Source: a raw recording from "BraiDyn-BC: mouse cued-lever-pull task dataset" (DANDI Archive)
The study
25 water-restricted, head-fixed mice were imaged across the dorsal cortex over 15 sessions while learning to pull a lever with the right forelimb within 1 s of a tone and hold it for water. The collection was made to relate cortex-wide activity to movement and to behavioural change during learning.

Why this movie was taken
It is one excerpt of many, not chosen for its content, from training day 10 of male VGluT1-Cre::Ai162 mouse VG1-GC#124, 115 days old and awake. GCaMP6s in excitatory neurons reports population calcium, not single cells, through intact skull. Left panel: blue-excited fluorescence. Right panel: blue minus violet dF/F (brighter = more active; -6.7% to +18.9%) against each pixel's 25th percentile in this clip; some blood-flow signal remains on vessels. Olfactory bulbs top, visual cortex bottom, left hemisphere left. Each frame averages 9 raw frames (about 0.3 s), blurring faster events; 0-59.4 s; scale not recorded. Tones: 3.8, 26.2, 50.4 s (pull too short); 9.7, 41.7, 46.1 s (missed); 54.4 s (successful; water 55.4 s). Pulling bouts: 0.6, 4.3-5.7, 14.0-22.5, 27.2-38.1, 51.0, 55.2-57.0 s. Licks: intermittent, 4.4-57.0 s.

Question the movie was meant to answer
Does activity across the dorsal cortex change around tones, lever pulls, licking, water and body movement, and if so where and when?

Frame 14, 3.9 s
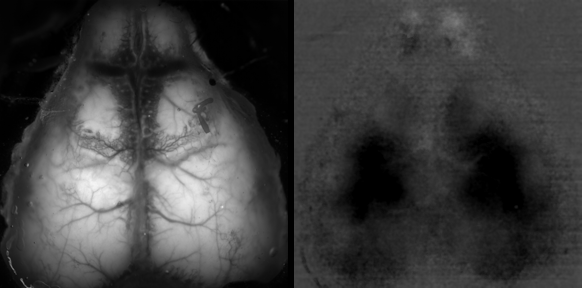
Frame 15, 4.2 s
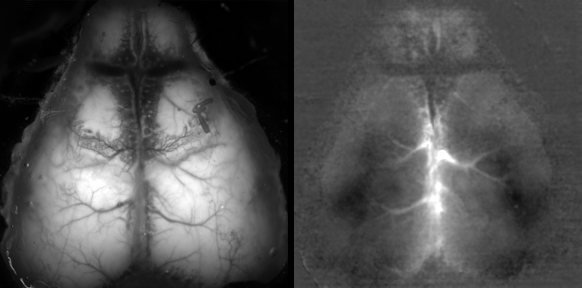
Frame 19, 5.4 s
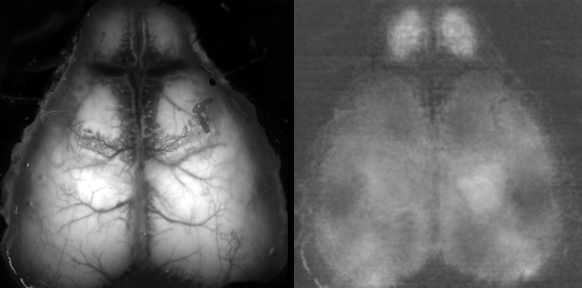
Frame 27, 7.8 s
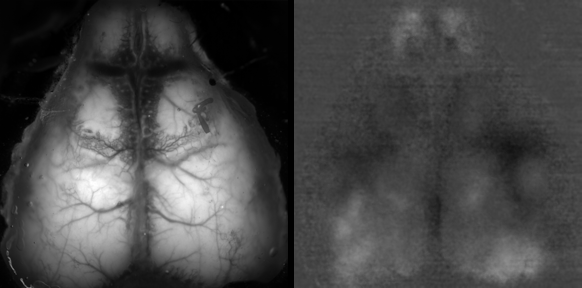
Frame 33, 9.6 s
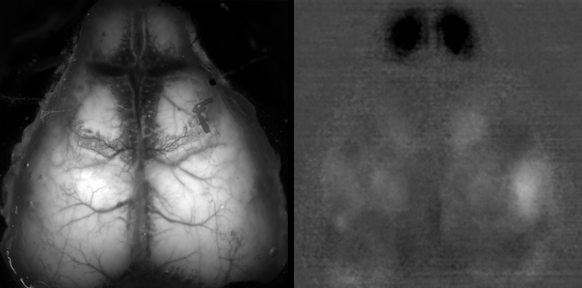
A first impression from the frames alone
Low lateral sensorimotor activity before a tone goes with a fast pull; high activity goes with a miss or a slower pull. Seen: lateral sensorimotor cortex is in a trough just before the tones at 3.8, 50.4 and 54.4 s. Pulls follow these at 4.3, 51.0 and 55.2 s, about 0.5-0.8 s after the tone. Frontal, lateral or barrel cortex is raised before the tones at 9.7, 41.7 and 46.1 s, all missed, and before 26.2 s, where the pull starts about 1 s later. The notes describe the states one by one but do not sort the tones this way. Inference: a quiet lateral cortex may mark a still, ready animal, while the anterolateral state marks whisking or licking that competes with the pull. There are only seven tones and the pattern was found after the fact, so this is a hypothesis. Imperfectly corrected blood flow could also help set the pre-tone level.

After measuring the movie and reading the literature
Quieter cortex before tones the mouse answers
In this one-minute clip the sides of the cortex were dimmer just before the four tones the mouse answered than before the three it ignored; other clips show only a weak, cortex-wide trend of the same kind, and the claimed link to pulling faster does not hold up.

The first reader proposed that a quiet lateral sensorimotor cortex before the tone marks a mouse about to pull quickly, while a raised one marks a coming miss or slow pull.

What could not be tested comes first: no face video, full sessions or directly seen violet channel were available, so the cause is open.

The troughs are there. Just before the tones at 3.8, 50.4 and 54.4 s, all answered in under a second, lateral cortex of both hemispheres sat at the 4th to 9th percentile of the clip. The other four tones were higher, but 9.7 and 26.2 s were only near baseline. The two highest, 41.7 and 46.1 s, owe much of their height to the blood-flow subtraction: raw blue fluorescence was -1.7% and +0.9% there, and raw blue does not sort the seven tones. Misses exceed responses in 12 of 12 pairs, but 11 of 12 once the window is lengthened or moved 0.3 s earlier.

Speed is the weak half. Level and latency are unrelated over all 21 answered tones in six movies (rho -0.28, p 0.22). The fast/slow split rests on one tone, 26.2 s.

Response versus miss fares better, though not well. In the three other movies with misses, the miss had the higher level in 32 of 42 pairs (p about 0.04, uncorrected). Two of these are the same mouse. Dropping either of two movies gives p 0.11, removing slow drift gives 29 of 42, and earlier windows fade to 23 of 42. In the trained sessions all eight tones that met a deep trough were answered, three of them in this clip; on day 1 both such tones were missed. Frontal and visual cortex together do as well (0.74), and with them regressed out lateral cortex tells nothing outside this clip (AUC 0.55). The trend, if real, belongs to a cortex-wide state.

Stillness is the natural candidate, since lateral activity follows body movement in six of six movies. But coarse load readings do not remove the effect or predict outcome alone. Licking is a partial companion: the 50.4 s tone was answered with the tongue already out.

The source paper does not sort pre-tone activity by outcome in the parts read. The idea is in print: widefield imaging found lower mean baseline before choices than misses, and faster responses with lower pre-stimulus rhythm power, strongest in somatosensory cortex. Self-initiated lever pulls follow reduced movement and motor-cortex inhibition.

I conclude that the pattern is really in the pixels, but small. Its outcome part may be a weak instance of known engagement-related quiet, with chance nearly as likely; its latency and lateral-specific parts are not supported.

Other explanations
1. Small-sample, after-the-fact sorting of a slowly varying trace, nothing more: about 0.4. For: seven tones, several boxes and windows, no single other movie significant, p 0.11 when either of two movies is dropped, fades with earlier windows or detrending. Against: same direction in 3 of 3 other movies, 32 of 42 pairs.
2. Blood-flow correction sets the level: about 0.1 as the whole explanation, and a clear contributor in this clip. Against as the whole: raw blue gives 32 of 42 in the others, and implied violet alone gives 0.40.
3. Local lateral readiness, lower meaning faster: about 0.05. For: the three lowest of four answered tones have faster pulls than 26.2 s. Against: latency rho 0.2 (4 tones, main), -0.24 (17 tones, others), -0.28 (all 21); fast versus slower-plus-missed in others p 0.20; lateral residual at chance outside main. Frontal cortex does as well in the others (0.79) but not in main (0.67), where lateral and barrel are better; that last point favours a lateral reading.
4. Licking raises lateral cortex and competes with the pull: may be one ingredient. For: licks in the 2 s before 41.7 and 46.1 s; lick time 0.66, p 0.047 with main. Against: 0.62, p 0.13 without main; 9.7 s missed with no lick; 50.4 s answered with tongue contact from 50.3 s. Whisking cannot be tested here.

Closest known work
PMC7758730 (opened), Cortical State Fluctuations during Sensory Decision Making: the nearest. SAME: widefield calcium imaging of mouse dorsal cortex; mean baseline fluorescence slightly but significantly lower before choice than miss trials; state effect global; 3-6 Hz power higher before misses, largest in somatomotor cortex, and lower power goes with faster responses, most strongly in somatosensory cortex; power effect also in an auditory task. DIFFERS: wheel choice, enforced quiescent period, latency tied to 3-6 Hz power and not mean level, large sample. LEFT AS NEW: only the cued lever-pull setting, in two mice and weakly.
PMC9671502 (opened), self-initiated lever pulls. SAME: widefield imaging, lever pull, body movement falls and motor cortex is inhibited before the pull, limb somatosensory cortex most informative. DIFFERS: no tone, so no hit or miss.
PMC11016285 (opened). SAME: uninstructed movement and pupil predict disengagement. DIFFERS: behaviour only, U-shaped relations.
PMC8285666 (seen in search only). Orofacial sensorimotor suppression after a cue, not before it.
PMC12307678: source of the data, opened; not reported in the parts read.

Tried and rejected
Windows of 1 to 4 frames and ends 0 to 0.9 s before the tone: the three troughs stay lowest at the gaps printed, but the full response/miss split holds only for 1-3 frames ending at the tone. My first draft wrongly said the ordering held for all windows. Anterior-lateral, barrel, forelimb, hindlimb, frontal and visual boxes: only wide lateral and barrel separate responses from misses fully in main. Latency correlation: rejected. Tone time in clip as a confound: 5/12 main, 24/42 others, so not the cause. Uncued pulls: pre-pull percentiles scatter from 0 to 99, so a lateral trough is not a general prelude to pulling, although low values are common in VG1-GC#119. Fast versus slower-plus-missed in other movies: p 0.20. Boxes in other mice were placed by scaling to hand-picked landmarks, not by atlas registration. No correction for multiple comparisons was made.

